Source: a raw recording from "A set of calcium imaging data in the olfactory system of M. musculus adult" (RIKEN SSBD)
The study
In vivo two-photon GCaMP imaging of the adult mouse olfactory system (sensory neuron cell bodies, their axon terminals in glomeruli, and mitral/tufted cells), comparing activity during nasal airflow and during odors at several dilutions.

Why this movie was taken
It is one of many recordings, not chosen for what it shows, and may be uneventful. Mitral/tufted cells (dendrites in glomeruli, inferred) express GCaMP3 in a living, tracheotomized mouse under artificial sniffing, one cycle per 0.6 s (inferred). Odor: ethyl hexanoate 1:100 (from the file label), for 12 s. Onset about 55 s is inferred from other trials of the series, so offset would be near 67 s; neither is recorded. Both panels show the same 441 x 24 µm strip, 0.66 µm per pixel, enlarged 3x. Top: fluorescence. Bottom: dF/F against the 48-53 s mean, blurred 4 µm: black no change, red +30%, yellow +80%, white +150% or more, blue -25%, cyan -50%. 274 frames, 0.102 s apart, each the mean of 3 scans, from 48.0 to 75.8 s of an 81 s recording. No motion or bleaching correction; detector offset not subtracted. No glomeruli or cells are labelled.

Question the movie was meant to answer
Does mitral/tufted cell calcium change around the odor exposure and, if so, where, when and in which direction, and is there any rhythm at the sniff cycle?

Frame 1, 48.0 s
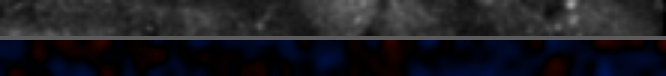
Mitral and tufted cells carry the olfactory bulb's output, and the strip probably crosses their dendritic tufts in several glomeruli. In the mouse, each glomerulus pools axons from sensory neurons that share one odorant receptor. Those axons release glutamate onto the tufts, while periglomerular and other interneurons inhibit both the terminals and the tufts. An odor can therefore excite some glomeruli and suppress others. Airflow alone can also drive some sensory neurons, partly through their mechanical sensitivity, so sniffing can pace the output cells without odor. Here a pump draws air through the nose every 0.6 s, and a fairly concentrated ester, ethyl hexanoate, should arrive near 55 s. GCaMP3 reports the calcium that enters with spikes and synaptic input, but it decays over several hundred milliseconds and will blunt a sniff rhythm.

The cells are now at pre-odor baseline. Resting GCaMP3 fluorescence shows diffuse, brighter neuropil domains tens of micrometres wide, plausibly glomerular tufts, with darker gaps that could be vessels or unlabelled cells, and a few compact bright spots that may be somata or thick dendrites. The dF/F shows only faint, patchy rises and dips that do not follow these domains, as expected from noise within the reference period. One frame cannot exclude weak sniff-locked activity.

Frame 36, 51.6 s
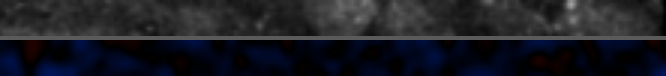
The mitral and tufted cells carry a weak sniff rhythm before any odor, without leaving their resting level. The brightest tuft and the tuft around the compact bright spots rise and fall by about 8 to 9% once per 0.6 s sniff, with crests near 49.3, 50.0 and 50.5 s. The dim domain and the far end swing by about 4 to 5%, and the tuft across the dark gap by only about 3%. All crest at nearly the same point in the cycle, so single frames show slight rises or dips along much of the strip.

The size of the swing follows glomerulus-like domains and is smallest across the gap, which a shared movement or lamp-like flicker would not produce; lateral drift is also below 1 µm. Airflow-driven release from sensory axons, partly through their mechanical sensitivity, is the likely source, although trace odors in the air could pace the same inputs. In other work, two-thirds of tufted cells and a smaller share of mitral cells in anesthetized mice showed sniff-locked calcium (PMC7378796). No domain shows a lasting change between 48.0 and 51.6 s.

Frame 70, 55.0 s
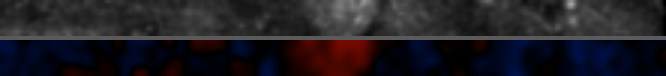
The mitral and tufted dendrites of one glomerulus appear to have switched on, probably as the first odor-laden sniff reaches the nose. Until then the brightest tuft only repeats its airflow rhythm, swinging about 4% to either side of baseline, with its usual crest near 54.8 s. At 55.0 s, when that rhythm should be near its trough, the tuft instead stands about 10% above baseline across a patch about 60 µm wide. Every other domain is still at its small trough, 1 to 4% below baseline.

The patch is glomerulus-sized and stops at the dark gap beside the tuft, which favors local synaptic drive over tissue movement or shared airflow. In repeat trials of this odor the same tuft leads, and its onset moves earlier by as much as the sniff rhythm does, so inhalation seems to set the moment at which odor reaches the receptors. Sensory axons tuned to ethyl hexanoate probably release glutamate here, and from other work, electrical coupling and glutamate spillover recruit sister dendrites together.

The neighboring tuft's faint rise near 53.4 s was one crest of the small pre-odor rhythm, not a response. The odor timing itself is inferred.

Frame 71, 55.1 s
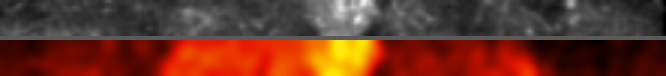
The mitral and tufted dendrites of several glomeruli are now responding within a single 0.1 s frame, so the earlier one-glomerulus reading caught only the first of a broader volley. The brightest tuft climbs to about +80%. Beside it, a dim domain about 95 µm wide jumps from baseline to roughly +40 to 50%, and the tuft across the dark gap, quiet one frame earlier, rises to about +20 to 30%. The tissue around the compact bright spots stays near baseline.

These unequal plateaus end in fairly sharp steps, and the resting pattern holds its place. That suits separate glomeruli receiving different sensory input better than one shared movement, although out-of-focus neuropil may blur the borders. At 1:100, ethyl hexanoate probably recruits lower-affinity receptors too. In other work, better-tuned glomeruli fire earlier, which could explain the lead of the brightest tuft, but a stronger response would also simply emerge from noise sooner. No domain shows clear suppression yet.

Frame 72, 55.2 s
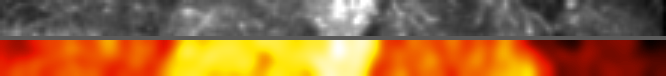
The mitral and tufted dendrites are still loading calcium on what is probably the same first odor sniff, and the response now spans most of the strip. The brightest tuft averages about +125%, reaching about +150% in its core, the dim domain beside it roughly +85%, and the domain across the dark gap about +50%. The "plateaus" of my last note were therefore levels on a still-rising front.

The domain at the far end has gone from about +13% to +40% in 0.1 s. It is climbing in step with the dim domain and the one across the gap, so its smaller signal points to weaker drive, or a dimmer and more diluted tuft, rather than a clearly later start. Around the compact bright spots dF/F has risen only to about +15%, perhaps partly from out-of-focus neuropil.

Fine branching processes brighten in place and the steep borders hold, favoring synaptic drive over movement. Sustained glutamate release with spiking probably keeps calcium entering; even through GCaMP3, the front has taken only about 0.2 s, well within one sniff. Uncorrected detector offset makes amplitudes in dim domains lower bounds. Any inhibition present is not yet visible as suppression.

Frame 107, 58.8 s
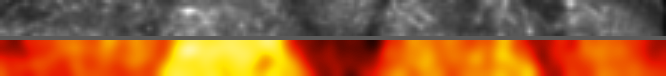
The glomeruli now run on different time courses, and three of them are visibly paced by the sniffs. After a first crest at 55.3 to 55.4 s, the dim domain, the one across the gap and the far end crest about every 0.6 s, swinging by about 15 to 35% of baseline per sniff. Each odor inhalation probably delivers a fresh volley of glutamate, and GCaMP3 partly clears between volleys. Averaged over sniffs, the dim domain falls from a peak near +130 to +140% to about +90%, the domain across the gap settles from a +85% first crest to about +55%, and the far end drops from a +60% first crest to about +35%.

The leading tuft instead collapses. It sits at or above +150% from 55.3 to 56.5 s, falls with a time constant of about 0.5 s, still rippling, to near +22% by 58.0 s, and is +17% at 58.8 s. That is near GCaMP3's own decay, so spiking and synaptic input probably nearly stopped. The active neighbors rule out odor loss or bleaching. Sensory neuron adaptation or depolarization block, periglomerular inhibition of terminals, or block of the output cells could explain it. In other work, sensitive mitral/tufted glomeruli often gave smaller responses as concentration rose, and a model attributed this to inhibition (PMC11908152).

The tuft with the compact bright spots was not merely picking up neighboring neuropil: it builds over several sniffs to about +125% near 57.0 s, then falls to about +45%. Weaker affinity or early inhibition could delay it.

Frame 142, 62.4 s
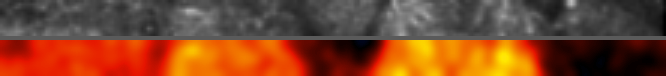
The glomeruli have split into two kinds: three still follow every sniff, while two fall silent although odor should still be arriving. The dim domain, the far end and the domain across the gap each swing by about 23 to 26% per sniff at 0.60 s, nearly in step. At the far end this is about five times the pre-odor swing, and its crests come roughly 60 ms earlier in the cycle, as stronger drive reaching threshold sooner could produce.

Under that rhythm, the sniff-averaged level of the dim domain adapts from about +86% to +61%. The far end holds near +35 to 40%, and the domain across the gap holds or creeps from about +55% to +60%. Such different trends in synchronized tufts argue for local control, perhaps receptor adaptation or inhibition differing between glomeruli.

The late-responding tuft falls from about +40% at 59 s to within a few percent of baseline by 62.4 s. With a time constant of about 1.5 s, that tail outlasts the leading tuft's decay, so drive there probably weakened over several sniffs. Its sniff ripple fades with it. The leading tuft eases from about +18% to +7% and swings by no more than about 4% per sniff, less than before the odor. Thus even its airflow-driven input appears to have been lost, through block of sensory axons or output cells or through strong inhibition.

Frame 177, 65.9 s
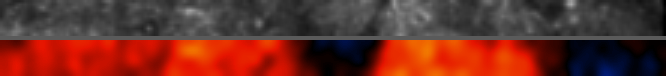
The output cells are adapting gradually in two of the three glomeruli that still follow the sniffs, although the inferred odor offset is about a second away. Averaged over each sniff, the dim domain declines from about +60% to just above +40% and the domain across the gap from about +63% to just under +50%; the far end stays near +35 to 40%. All three still swing by about 22 to 24% per 0.6 s sniff, so each inhalation keeps delivering odor. Weaker delivery alone would be expected to lower the far end too, so sensory adaptation or growing inhibition is the likelier cause.

The late-responding tuft settles 1 to 3% below baseline from about 63.6 s, and its sniff rhythm, about 8 to 9% before odor, has shrunk to about 3%. A focus shift or bleaching could lower the level slightly but would not remove the rhythm selectively. Together these changes suggest that its ongoing drive is suppressed, and repeat trials of this odor dip at the same time, by up to about 9%. Granule or periglomerular inhibition could do this, as could sensory axons that are themselves silenced. The leading tuft is likewise almost without rhythm, but stays slightly above baseline.

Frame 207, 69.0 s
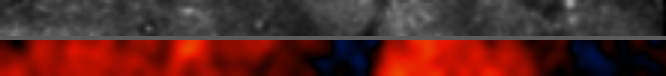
The output dendrites lose most of their sniff-locked drive at about 67.0 s, as expected if the odor stops there, twelve seconds after onset. Their swing per sniff drops within about one cycle, from about 18% to 6% across the gap, 18% to 9% at the far end and 18% to 11% in the dim domain. The sniff-averaged level falls more slowly: the dim domain from about +41% to +18%, the domain across the gap from about +46% to +29%, and the far end from about +35% to +22%. GCaMP3 alone should have cleared faster, so some calcium entry continues. Odor lingering in nasal mucus, sensory afterdischarge or persistent firing could sustain it.

The timing within the cycle changes too. The far end keeps its rhythm, whereas the dim domain now crests about 0.2 s later, near 67.6, 68.2 and 68.8 s. Weak residual odor needing longer to reach threshold, or inhibition early in the cycle, could delay it. Dendrites around the brightest process swing more strongly, between about +30 and +60%, but in step with the rest of the dim domain, so one glomerulus is enough to explain them.

The late-responding tuft stays about 3% below baseline until it returns to baseline near 68.7 s, and the leading tuft dips by 2 to 3% from about 68.5 s, both still with little rhythm.

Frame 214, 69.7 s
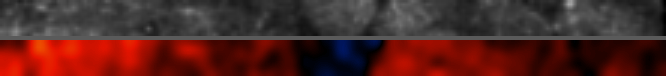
The odor-driven dendrites keep relaxing over this single sniff cycle, without a sudden shutdown. The domain across the gap slides from about +28% to +17%, continuing a decline with a time constant of a few seconds. That is slower than GCaMP3's own clearance, so input is waning rather than absent.

The dendrites around the brightest process rise from about +22% to +43% at 69.4 s and return to about +23% by 69.7 s. This is one crest of the sniff rhythm, timed 0.6 s after the previous crest, and needs no focus shift. It shows that the dim domain is still being driven once per cycle, probably by residual odor or by airflow itself.

The late-responding tuft moves from about 2% below baseline to 7 or 8% above it, with a small crest near 69.4 s, in step with the brightest process. Its suppression therefore seems to be lifting, although one cycle cannot show whether that lasts. The far-end dendrites remain active near +20 to 27%, consistent with lingering odor or afterdischarge, while the leading tuft stays 2 to 4% below baseline.

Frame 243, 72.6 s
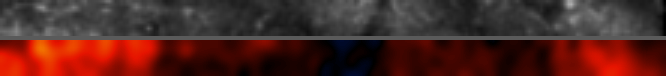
The output dendrites of the late-responding tuft become active again about two to three seconds after the inferred odor offset, and they resume following the sniffs. Their sniff-averaged dF/F climbs from about +10% at 69.8 s to +21% at 71 s and +23% at 72 s. On top of this, crests near +20 to 30% come every 0.6 s, at 70.1, 70.6, 71.2, 71.8 and 72.4 s, each swinging by about 11%. The signal therefore rises to a paced plateau rather than in separate bursts.

Release from inhibition would restore a drive that was missing during odor, as would sensory axons recovering from adaptation or block. In other mice, imaged mitral/tufted glomeruli formed off-responses opposite to their odor responses, and release of odor-evoked inhibition was the suggested cause (PMC13066794). The same late rise recurs in repeat trials, so chance spontaneous bursting is unlikely.

The far-end dendrites hold near +26 to 28%, swinging by about 10% per sniff. Their crests fall about 0.2 s before those of the late responder, although the two tufts crested nearly together before odor. The inputs or inhibition shaping the two must now differ in timing. The domain across the gap fades from about +18% to +10%, the dim domain does likewise with shrinking sniff crests, and the leading tuft stays 1 to 4% below baseline until it returns near 72 s.

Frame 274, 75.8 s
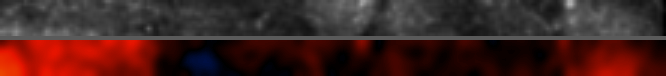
The output dendrites of the late-responding tuft stay active and locked to the sniffs for the rest of the recording. Their sniff-averaged dF/F holds near +26% until about 74 s and eases to about +20% by 75 s. Each 0.6 s cycle swings by about 13%, with crests up to about +33% and troughs near +13 to 15%. The ups and downs are thus the sniff cycle, not slow waxing and waning. The swing now exceeds the tuft's pre-odor rhythm of 8 to 9%, so recovery has overshot the airflow-driven state, through rebound from inhibition, renewed excitability or residual odor.

The far-end dendrites remain at about +24 to 28%, with swings of about 8% that stay out of step with the late responder. Calcium entry there evidently outlasts the inferred offset by over eight seconds, from lingering odor, afterdischarge or persistent firing. The dim domain is back within a few percent of baseline, and the one across the gap lies about 5 to 8% above it.

The leading tuft climbs to about 5% above baseline, strongest at its gap edge, and a sniff ripple of about 6% returns. Its airflow-driven input is probably recovering, several seconds after the odor, so its earlier silence was reversible.

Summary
Mitral and tufted cells carry odor output from the bulb, and their dendritic tufts collect glutamate from receptor-specific sensory axons under local inhibition. From 48.0 to about 54.9 s the tufts stayed near resting calcium but carried a weak rhythm at the 0.6 s sniff, strongest (8 to 9% swing) in the brightest tuft and the tuft around the compact bright spots. Near 55.0 s, the inferred ethyl hexanoate onset, the brightest tuft rose first; by 55.2 s most domains were responding. That leading tuft reached +150% or more from 55.3 to 56.5 s, then collapsed to about +20% by 58.0 s. The late responder peaked near +125% at 57.0 s and faded by about 62 s. Both then lost most of their sniff rhythm. The dim domain, the domain across the gap and the far end followed every sniff with swings of about 25% while adapting to different degrees. At about 67.0 s their swings dropped within about one cycle, marking the probable odor offset. By 75.8 s the dim domain was near baseline and the one across the gap only a few percent above it. The far end stayed near +24%, and the late responder had regained a sniff-locked plateau from about 70 s. Adaptation and inhibition probably shape these differences, but calcium alone cannot separate them.

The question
Yes: calcium changes around the odor, mostly upward, in sharply bounded domains from 55.0 s, and a sniff rhythm is clear. Its period is 0.60 s before, during and after odor. Before odor it is weak and unequal between domains; during odor it grows to about 25% in three domains and shrinks in two; after 67 s it falls again. Movement or illumination cannot explain a rhythm that grows in some domains while it nearly vanishes in their neighbors, and whose relative timing changes afterward. Suppression is shallow in level (1 to 3% below baseline in the late responder, 63.6 to 68.6 s; up to about 9% in repeat trials), but the loss of its ongoing rhythm and its recurrence in three other trials make it probable. Glomerular identity and odor valve timing remain inferred, although onset tracks the sniff phase and the whole sequence repeats across trials.

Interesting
1. The strongest, earliest tuft shuts down within about 3 s while odor still drives its neighbors, and loses even its airflow rhythm until after 72 s. Sensory adaptation or depolarization block, presynaptic inhibition, or block of the output cells could explain this. I am confident of the collapse, not its cause. Imaging axon terminals and tufts together across dilutions, with GABA-B blocked locally, would help separate these.

2. The late-responding tuft rises, falls silent during odor, and returns as a sniff-locked plateau averaging +20 to 26% after offset. Rebound from inhibition or recovering sensory input could explain it. I am confident that it is real, since four trials agree; blank trials, a recorded odor valve and imaging of the sensory terminals would test the cause. Off-responses in mitral/tufted glomeruli have been seen in other mice (PMC13066794).

3. Sniff timing differs between glomeruli after the odor. All domains crested nearly together before it, but afterward the late responder and the dim domain crest about 0.2 s after the far end. Residual odor reaching threshold later, or altered inhibition, could shift them. I am confident of the shift and unsure of its source. Varying odor duration and flow, with the sniff pump recorded, would test this.

4. The far end stays elevated more than eight seconds past the inferred offset. Lingering odor on a sensitive receptor or persistent firing could sustain it; photoionization monitoring and terminal imaging would help tell.

